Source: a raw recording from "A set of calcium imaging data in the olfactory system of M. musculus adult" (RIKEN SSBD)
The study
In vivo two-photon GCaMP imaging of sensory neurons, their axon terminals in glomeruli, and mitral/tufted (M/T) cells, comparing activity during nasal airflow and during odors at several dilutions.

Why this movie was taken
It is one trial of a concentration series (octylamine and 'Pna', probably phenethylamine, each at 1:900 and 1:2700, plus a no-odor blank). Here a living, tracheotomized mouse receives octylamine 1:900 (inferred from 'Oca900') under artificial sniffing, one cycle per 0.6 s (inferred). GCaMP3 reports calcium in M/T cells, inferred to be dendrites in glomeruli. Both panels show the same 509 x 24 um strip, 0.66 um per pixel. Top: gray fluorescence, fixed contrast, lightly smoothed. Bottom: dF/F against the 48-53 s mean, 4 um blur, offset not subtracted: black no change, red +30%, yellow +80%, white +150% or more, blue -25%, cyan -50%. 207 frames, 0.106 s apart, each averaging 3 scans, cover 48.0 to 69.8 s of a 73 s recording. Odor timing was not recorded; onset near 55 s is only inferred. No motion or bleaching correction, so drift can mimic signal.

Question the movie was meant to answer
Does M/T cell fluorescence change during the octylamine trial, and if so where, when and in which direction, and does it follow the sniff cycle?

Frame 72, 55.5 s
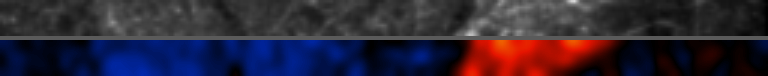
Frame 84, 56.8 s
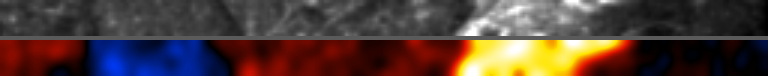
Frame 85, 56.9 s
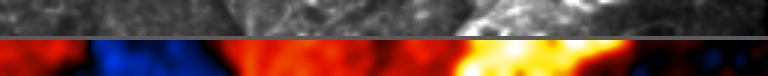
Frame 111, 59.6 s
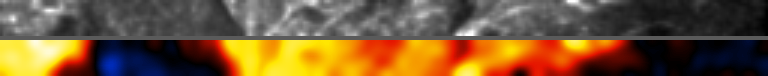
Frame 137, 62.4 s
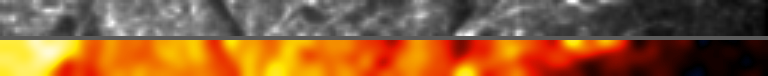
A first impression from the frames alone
One glomerulus changes from odor suppression to excitation in sniff-sized steps. Seen: this territory is low until about 58 s and returns to baseline around 59-60 s. Successive sniff peaks then reach about 12, 24, 34 and 55% by 61.7 s, with puncta brightening in place. Its neighbors were already high, so scattered light cannot produce the new puncta. The rise starts before the likely odor offset (the 61.5 s far-end burst) and steepens just after it. Inference: each sniff may add receptor drive that gradually overcomes inhibition, with release at offset adding to it. A per-sniff accumulation of excitation under ongoing inhibition would mean the sign of a glomerulus depends on the number of sniffs taken.

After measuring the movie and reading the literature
A smell-silenced glomerulus rebounds when the smell stops
In one mouse, a small patch of smell-processing neurons dimmed from the first sniff of odor and brightened above its resting level around the time the odor apparently stopped, in 4 of 4 odor trials; only in the single trial with the strongest octylamine did it climb back to rest, or slightly above, while the odor was apparently still on.

What could not be tested comes first. The sniff-counting idea cannot be tested here: sniff number equals elapsed time at one fixed rate, and a staircase blurred by the indicator went unrecognised in 196 of 200 simulations. Odor timing is inferred, and each condition has one trial in one animal.

An odor can silence a glomerulus's output neurons as well as excite them. In octylamine 1:900 the territory falls to about -20 % on the first odor sniffs, returns to baseline near 59.5 s, reaches +38 % in the last sniff before inferred offset and +86 % two to three seconds later. Baseline sniff-to-sniff scatter is about 3 %. The same puncta dim and re-brighten in place. The change of sign is real over the whole trial.

How far it goes before offset is less certain. Bright puncta measured against dim pixels reach only 106 %, within baseline scatter; template projection gives 115-133 % and scatter subtraction +25 %. Light from bright neighbours therefore inflates the early rise, although it cannot explain it all: the central neighbour is flat while this territory climbs most.

The other trials show what is general. In 4 of 4 odor trials the territory is suppressed in the first odor sniff and jumps by 16-31 points in the sniff of the far-end burst. In the three other odor trials it is at or below baseline until then, and the jump is the largest of 27 sniff increments whichever part of the territory or window is used. In octylamine 1:900 the jump exceeds the extrapolated ramp by only 10-22 points. The scatter-resistant overshoot in the other three is small (peaks of 111-124 %).

I favour two overlapping components (about 0.65): an offset-locked release from suppression, and a slow rise during odor that is large only in the one trial with octylamine 1:900. Causes are untested. A switching pulse may contribute to the jump (about 0.4): the blank has small pulses near 55 and 61 s, but the one at 61 s fades within a sniff, while the odor-trial rise lasts about 3 s or more. Late receptor recruitment and fading inhibition are equally open for the ramp.

The record has no paper text and the source paper was not found. The nearest paper opened, PMC8059884, reports slow concentration-dependent facilitation and suppression across sniffs; PMC11908152 reports sign change with concentration. What is left as new is one glomerulus where the offset and within-odor components can be told apart. Varying odor duration and sniff rate independently would test it.

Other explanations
1. Per-sniff accumulation (first reader): about 0.15. For: monotonic rise over about 7 sniffs with ripple. Against: smooth fit preferred. Untestable here: a blurred staircase would be missed, and sniff number equals elapsed time at a fixed 0.6 s cycle.
2. Scattered or out-of-focus light: about 0.95 that it adds to mean F, about 0.05 that it explains everything. For: dim pixels and the right side rise first; bright-minus-dim is only 106 % before offset. Against: central glomerulus flat at 119-122 % while the territory gains about 41 points; scatter subtraction leaves -26 to +25 %; offset jumps in 3 of 3 other odor trials occur beside weakly changing central tissue.
3. Motion or focus: about 0.03.
4. Switching pulse (air pressure, or a brief odor surge) contributes to the offset jump: about 0.4. For: same one or two frames as the far-end burst in 4 of 4; the blank itself shows pulses near 55.1 s (up to +17 points in the territory, +25 far) and weaker ones near 61.1 s (up to +8 and +17). Against as the whole cause: the blank's 61 s pulse is gone within a sniff, whereas the mean rise lasts about 3 s or more in 4 of 4 odor trials.
5. Slow odor build-up or late receptor recruitment: about 0.4 as the cause of B; compatible with A.

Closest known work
NEAREST: PMC8059884 (opened). Glutamate and M/T calcium over repeated inhalations show facilitating, adapting, suppressive and biphasic patterns that vary with odor and concentration; higher concentration recruits slowly increasing responses in weakly responsive glomeruli; calcium suppression was nearly always accompanied by glutamate suppression. Same: slow, dose-dependent rise across sniffs. Left as new: one glomerulus in which suppression, a within-odor recovery (1 trial) and an offset-locked rise (4 of 4 trials) can be told apart; the passages read do not describe this.
PMC11908152 (opened): M/T glomeruli suppressed at low and excited at high concentration (10 % of categorised). Differs: between concentrations, not within a trial.
PMC8578712 (opened): M/T suppression persists under GABA-B block, is eliminated by APV+NBQX; multisynaptic circuits shape dynamics across sniffs.
PMC6597857 (opened): inhalation-linked M/T suppression under artificial inhalation.
PMC8127944 (opened): cites rebound excitation after inhibition in tufted cells.
PMC4672005 (opened): M/T temporal profiles change with concentration and adaptation; no sign reversal in passages read.
PMC3610170 (opened): offset sniff bursts in awake mice can mimic off responses; not applicable to fixed artificial sniffing.
PMC3578271 (search abstract only): juxtaglomerular neurons coding odor offset.
Patterson et al. 2013 (cited in PMC8059884): lead only; not opened.

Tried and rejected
Tests needed and status. Motion/focus, duplicates, saturation: run, clean. Scatter: run by central time course, lateral profile, bright-minus-dim, template and subtraction; substantial contribution, not the whole effect. Staircase v smooth: run with positive control; smooth preferred in Oca900, near-equal in Oca2700 and Pna900, staircase favoured in Pna2700, and blind to blurred steps, so no conclusion. Offset jump robustness to ROI and timing: run. Blank switching pulses: run, small pulses present and against a purely neural reading. CANNOT be run: varying odor duration or sniff rate, same-condition repeats, true valve timing, glutamate imaging. Offset as the SOLE cause in Oca900: rejected, recovery starts about 3.5 s before it.
Processing: 3-scan averaging (0.106 s) and light smoothing cannot create changes lasting seconds. The colour panel's 4 um blur spreads neighbours' signal, so I used the gray panel only, with gamma undone. Unsubtracted detector offset and display contrast scale amplitudes without changing sign; bright-minus-dim cancels a constant offset. The excerpt stops at 69.8 s, so full return is not seen in Oca900.

